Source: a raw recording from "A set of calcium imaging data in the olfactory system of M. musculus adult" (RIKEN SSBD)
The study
In vivo two-photon GCaMP imaging (Olympus FV1000) of sensory neurons, their axon terminals in glomeruli, and mitral/tufted cells, comparing activity during different nasal airflows and during odors at several dilutions.

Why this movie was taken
It is one recording of a set testing odor mixtures under periodic or continuous airflow, not chosen for what it shows. It films mitral/tufted cells (dendrites in glomeruli, inferred) in a living mouse; GCaMP variant not recorded. Odor: valeraldehyde + amyl acetate mixture 'VALaa', 1:100000 (from the file label; proportions unknown). Airflow: periodic, one artificial sniff per 0.6 s (inferred). Stimulus times are not recorded; the first of six presentations is inferred, from other sampled trials of the series, to start at about 48 s. Both panels show the same 509 x 24 µm strip. Top: fluorescence (gray, fixed contrast, lightly smoothed). Bottom: dF/F against the 41-46 s mean (4 µm blur): black no change, red +30%, yellow +80%, white +150% or more, blue -25%, cyan -50%. 188 frames, 0.106 s apart, each the mean of 3 scans, cover 41.0-60.8 s of a 315 s recording. No motion or bleaching correction; detector offset not subtracted.

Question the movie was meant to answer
Does fluorescence along the strip change with the sniff cycle or around the inferred odor time, and if so where, when and in which direction?

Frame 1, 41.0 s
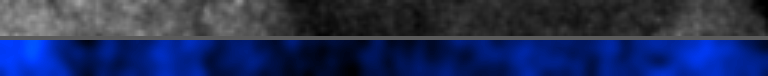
Mitral and tufted cells are the olfactory bulb's output neurons. Each sends an apical dendritic tuft into a glomerulus, where sensory axons expressing one receptor type release glutamate onto it, while periglomerular and other local interneurons shape that input through inhibition. GCaMP in the tufts brightens as calcium enters during depolarization and spiking. Airflow can drive this circuit even without odor, since many sensory neurons also respond to mechanical pressure in other work, so the artificial sniffs, one per 0.6 s, may impose a rhythm that the valeraldehyde and amyl acetate mixture will then strengthen, shift or suppress.

The strip probably crosses several glomeruli: fluorescence is strong and mottled along roughly one third, as expected of dense dendritic neuropil, weak through the middle, and moderate again near the opposite end. The weak stretch could hold fewer labelled dendrites or less resting calcium.

About 7 s before the inferred odor, calcium is below its 41–46 s average along most of the strip, most clearly at the two ends, where the fall approaches or slightly exceeds 25%. This fits tufts caught between sniff-driven rises, but a slow drift or tissue movement could look the same in one frame; repetition at 0.6 s would decide.

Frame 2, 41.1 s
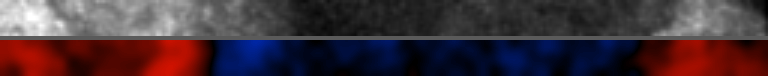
Mitral and tufted tufts at the two ends of the strip have taken up calcium together within about 0.1 s, before the inferred odor. GCaMP there swings from roughly 10–25% below average to about 10–20% above, while the middle stays slightly below. The mottled texture brightens in place, and so fast that slow drift is now unlikely; lateral movement also fits poorly, though a brief focus shift is not excluded.

The rise stops abruptly within the strongly fluorescent third: its outer part fills, but the adjoining neuropil is still about 10% below average. That edge probably marks a border between glomeruli, whose tufts receive input from different receptor types.

Such a steep, simultaneous rise suggests a synchronous volley of glutamate from sensory axons, perhaps driven by airflow through mechanically sensitive neurons. The glomeruli that have not risen may lack that input, receive it later, or be held down for now by local inhibition. One rise cannot yet establish sniff locking.

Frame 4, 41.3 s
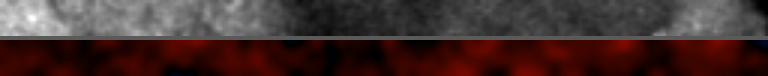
Mitral and tufted tufts in different glomeruli are peaking in sequence. Calcium at the two ends crests near 41.2 s, around 20% above average, then falls within about 0.1 s to only slightly above it. Meanwhile the neuropil beyond the sharp border and the middle of the strip climb from below average to about 3–10% above. These glomeruli are therefore neither unresponsive nor held down throughout; they fill later and less.

A lag of about 0.1–0.2 s would be a substantial part of a 0.6 s sniff, so each glomerulus may have its own preferred phase. Later or weaker sensory input could cause this, as could early feedforward inhibition by periglomerular cells. In other work, tufted cells fire earlier in the sniff than mitral cells, but cell type cannot be read here.

A small focus shift may contribute to so quick a fall, though opposite changes on either side of a fixed border argue against movement alone. Repetition is still needed to show sniff locking.

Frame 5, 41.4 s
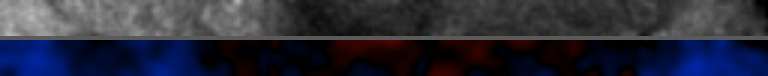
The mitral and tufted tufts at both ends have come off their peak and are emptying. GCaMP there drops from slightly above average to roughly 10% below in 0.1 s, dimming with its mottled texture in place. The delayed neuropil inside the strongly fluorescent third falls back to average too, so its rise was brief. The middle is also near average, holding patches just above it, which fits a later phase there, though changes this small are close to noise.

Falling below average need not mean inhibition, because the reference itself includes the peaks. Glutamate release probably stopped between airflow pulses, perhaps helped by periglomerular inhibition, while calcium was cleared. The fall is brisk for a calcium indicator, so rhythmic focus movement stays possible, but sniff-locked calcium has been imaged from these cells with GCaMP6f in other work (PMC7378796), so speed alone does not require movement. The ends have gone from low to high to low in about 0.4 s; sniff locking predicts another rise by about 41.7 s.

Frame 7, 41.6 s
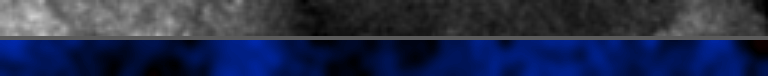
The end tufts have passed their calcium minimum and begun to refill, while the delayed neuropil is still emptying. GCaMP at both ends bottoms near 41.5 s, about 20–25% below average, then climbs to roughly 10% below by 41.6 s. Over the same 0.1 s, the neuropil beyond the sharp border falls further, to about 12% below, and the middle stays or sinks slightly below average. The lag seen on the rise therefore returns on the fall, at the same border, which strengthens the idea of glomeruli with different preferred phases.

The low at 41.5 s comes about 0.5 s after the one at 41.0 s, close to one sniff given the frame spacing. A new volley of sensory glutamate has probably begun to reach the end tufts, as sniff locking predicted, though their calcium has not yet exceeded average. Rhythmic focus movement in time with breathing or airflow could repeat too, so repetition alone will not exclude it.

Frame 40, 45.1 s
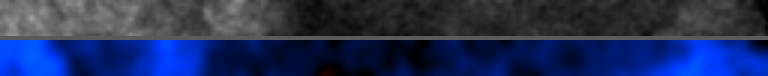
Mitral and tufted tufts are still cycling in the same spatial order, which now makes sniff locking likely about 3 s before the inferred odor. Calcium at the ends refills between 44.6 and 44.7 s, six 0.6 s sniffs after the rise seen at 41.1 s, and by 45.1 s it is again about 20–25% below average. Nothing suggests a lasting drift.

The early group also divides slightly. The tufts beside the sharp border peak at 44.7 s and are already near or below average by 44.9 s, while those at the ends stay high through 44.8 s. Across the border, neuropil peaks at 44.9 s. A single rigid focus shift would mostly give in-phase or opposite changes, so these graded lags favor neural timing, though some movement may contribute. Glomeruli probably receive airflow-driven glutamate at different latencies, perhaps shaped by local inhibition.

The delayed neuropil reaches only about 15–20%, and its full swing is roughly half that of the ends, so it differs in strength as well as phase.

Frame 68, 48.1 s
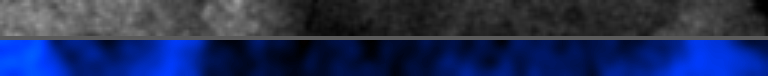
Mitral and tufted tufts are still following the airflow rhythm, with no recognizable odor response by 48.1 s. Five 0.6 s sniffs after the previous frame, the ends are back at nearly the same low, about 20–25% below average, so neither baseline calcium nor sniff phase has shifted. If odor did start near 48 s, it has not yet reached the sensory neurons in an effective pulse.

The latest cycle keeps the main sequence: the end tufts rise at 47.7 s and crest near 20% at 47.8 s, while neuropil across the sharp border crests at about 12% at 47.9 s and outlasts them at 48.0 s. The half of the weak middle nearer the opposite end also rises late, by roughly 5–10%, cycle after cycle, so its delay is not noise; the other half barely moves. The small lead of the border tufts is not clear here, since they and the ends both peak at 47.8 s. Airflow-driven glutamate probably sets this rhythm, which is absent in companion recordings of this tissue under continuous airflow; pulsed flow could still move the tissue a little.

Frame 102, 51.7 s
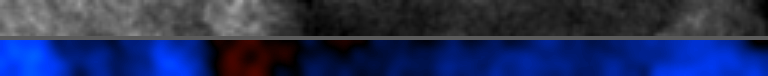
Odor has driven a strong, brief response in glomeruli that were dim before it. Between 48.7 and 48.8 s the mitral and tufted tufts across most of the weak middle fill abruptly, reaching 80–105% above average at 48.9 s, falling to about 30% at 49.4 s, filling again to 80–100% at 49.6 s, and fading by 50.0 s. The two crests match two sniffs and come about 0.1 s earlier than this region's airflow crest, as expected when receptors for a mixture component release far more glutamate. A step in brightness suggests at least two glomeruli here. Another, between the bright end and the border tufts, reaches about 65% at 49.0 s but only 20% on the second sniff, and the opposite end reaches 30%.

The neighbours do the reverse. The bright end loses its crest for two sniffs and sinks to about 30% below average. The glomerulus across the sharp border misses its rises, lying 4–18% below, then overshoots to about 20–28% in the sniffs at 50.3, 50.9 and 51.5 s, roughly twice its pre-odor crest. Opposite changes within fixed borders rule out a focus shift as the main cause. Lateral inhibition is likely: in other work suppression of some glomeruli deepens as others are excited (PMC11908152). The overshoot is probably rebound or disinhibition, since it follows the odor response.

The part of the middle nearer the opposite end now undershoots, about 14% below at 50.5 s, and misses its airflow rises, perhaps through sensory adaptation or feedback inhibition.

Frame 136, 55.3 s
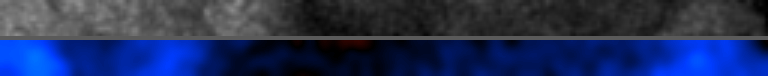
The glomerulus across the sharp border has lost its overshoot and rejoined the airflow rhythm. Its crest is already down to about 15% by 52.1 s and stays at 11–16% through 55.1 s, the same as before odor. At 55.3 s its mitral and tufted tufts are about 5% below average, as at this phase before odor. The rebound therefore lasted about three sniffs, which fits a transient release from inhibition or a short-lived rise in excitability better than odor lingering at its own receptor.

The part of the middle that had been most excited recovers more slowly. Its late airflow rise is almost absent at 52.0 s, near average at 52.6–53.3 s, and about 7% above average by 54.4 and 55.1 s, still a little below its earlier size. This gradual, reversible return argues against bleaching and suggests that sensory neurons recover from adaptation, or that inhibition onto these tufts or their sensory terminals wears off, over several seconds.

The ends still fill first and return to about 20–28% below average, with crests within their earlier range. The tufts beside the border empty before the ends at 55.1 s, so that small lead has reappeared.

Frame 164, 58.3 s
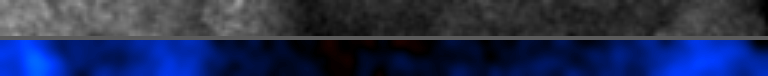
The mitral and tufted tufts have settled back into the airflow-driven rhythm, about 10 s after the inferred odor onset. Five sniffs on, the ends are again about 20–25% below average and the glomerulus across the sharp border is about 5% below it. That glomerulus's sampled crests vary from about 6 to 20%, with no sustained return of the overshoot seen up to 51.5 s, so its change around the odor looks transient.

Timing among glomeruli is intact. The ends crest at 57.9 s, border tufts empty by 58.0 s, and the middle stays a few percent above average at 58.2 s, after the ends have fallen below it. The middle's late rise, now about 4–7%, has recovered most of its size, which supports a reversible loss of drive after its strong odor response.

The bright end swings as widely as before odor: its crests of 18–22% lie within the range set by catching a brief peak between frames. Airflow therefore probably delivers an undiminished volley there, whatever adaptation the odor left elsewhere.

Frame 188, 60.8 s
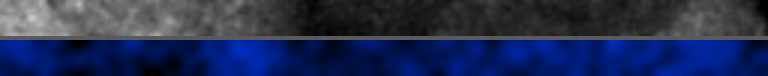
The mitral and tufted tufts are beginning another airflow-driven cycle about 13 s after the inferred odor onset. Calcium at the ends has climbed from about 25–30% below average at 60.7 s to roughly 12% below, while the glomerulus across the sharp border is still emptying, as at 41.6 s. In the preceding cycle the ends rose at 60.3 s, the later glomerulus and middle followed at 60.4 s, and both were still slightly above average at 60.5 s as the ends emptied. This fixed order at the sniff interval still fits glomeruli receiving sensory glutamate at different latencies, though rhythmic movement is not fully excluded by this recording alone.

The bright end's crest is nearly equal in two frames, about 16–17%, so its true peak lies between them; a little earlier, at 59.1 s, the same tufts reached 28%. Their airflow response has therefore not run down. The later glomerulus varies likewise, from about 9 to 17%, around its pre-odor size, with no lasting trace of its overshoot.

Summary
Mitral and tufted cell tufts receive glutamate from sensory axons in glomeruli, while local interneurons shape that input; GCaMP reports the resulting calcium. Before the odor, calcium rose and fell with each 0.6 s artificial sniff, probably because airflow activates mechanically sensitive sensory neurons. Both ends filled first, swinging from about 20–25% below average to 20% above. The glomerulus across a sharp border, and part of the dim middle, followed about 0.1–0.2 s later with smaller swings.

From 48.8 to about 50.0 s the odor drove the dim middle, nearly half of the strip, to 80–105% above average in two crests at 48.9 and 49.6 s. One glomerulus near the bright end reached about 65% at 49.0 s and the opposite end about 30% at 48.9 s. At the same time the bright end and the glomerulus across the sharp border lost their airflow rises. The latter then overshot to about 20–28% for three sniffs, until 51.5 s, while the part of the middle nearer the opposite end undershot by about 14% and regained most of its rhythm over some 4 s. By the end the airflow pattern was close to its earlier form.

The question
Answered yes for both, with limits. Sniff-cycle change occurs along most of the strip, early at both ends and later across the border and in the middle. Companion recordings under continuous airflow lack this rhythm, so pulsed flow drives it. Neural input is the best reading, because lags respect fixed borders and the texture does not shift sideways; a small airflow-locked focus change is not excluded.

Around the inferred odor time, fluorescence rises strongly in the middle, in one glomerulus near the bright end, and modestly at the opposite end, starting at 48.8 s. It falls, or loses its rhythm, at the bright end and across the sharp border. Three companion recordings of the same mixture, in either label order and with either airflow, show the same strong rise in the middle at 48.6–49.0 s. The odor probably arrives in pulses, since two crests appear even under continuous flow. Stimulus times are inferred, and this is one presentation.

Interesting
1. Tufts at the two ends, over 400 µm apart, share an early phase, while tissue between them lags. Their sensory axons may have similar mechanical sensitivity or airflow access. The timing is fairly secure, its cause less so. Faster imaging with a calcium-insensitive red marker would test movement; changing airflow rate or blocking glutamate receptors would test the input.

2. Strong excitation of some glomeruli coincides with suppression of others, followed by overshoot in one. The other periodic-airflow trial repeats this, but under continuous flow the border glomerulus rises slightly instead, so the odor seems to cancel airflow-driven activity. Lateral inhibition and rebound are likely; in other work weak inhibition from many glomeruli is commoner in late-phase cells (PMC6367436). Confidence is moderate. Local GABA receptor blockade, and each component alone, would test it.

3. After its odor response, part of the middle drops below average and loses its airflow rises, then recovers over several seconds. Under continuous flow the drop is small, which suggests that the airflow response itself is reduced. Sensory adaptation or presynaptic inhibition could do this. Confidence is low to moderate. Simultaneous imaging of axon terminals and tufts would show where the loss arises.

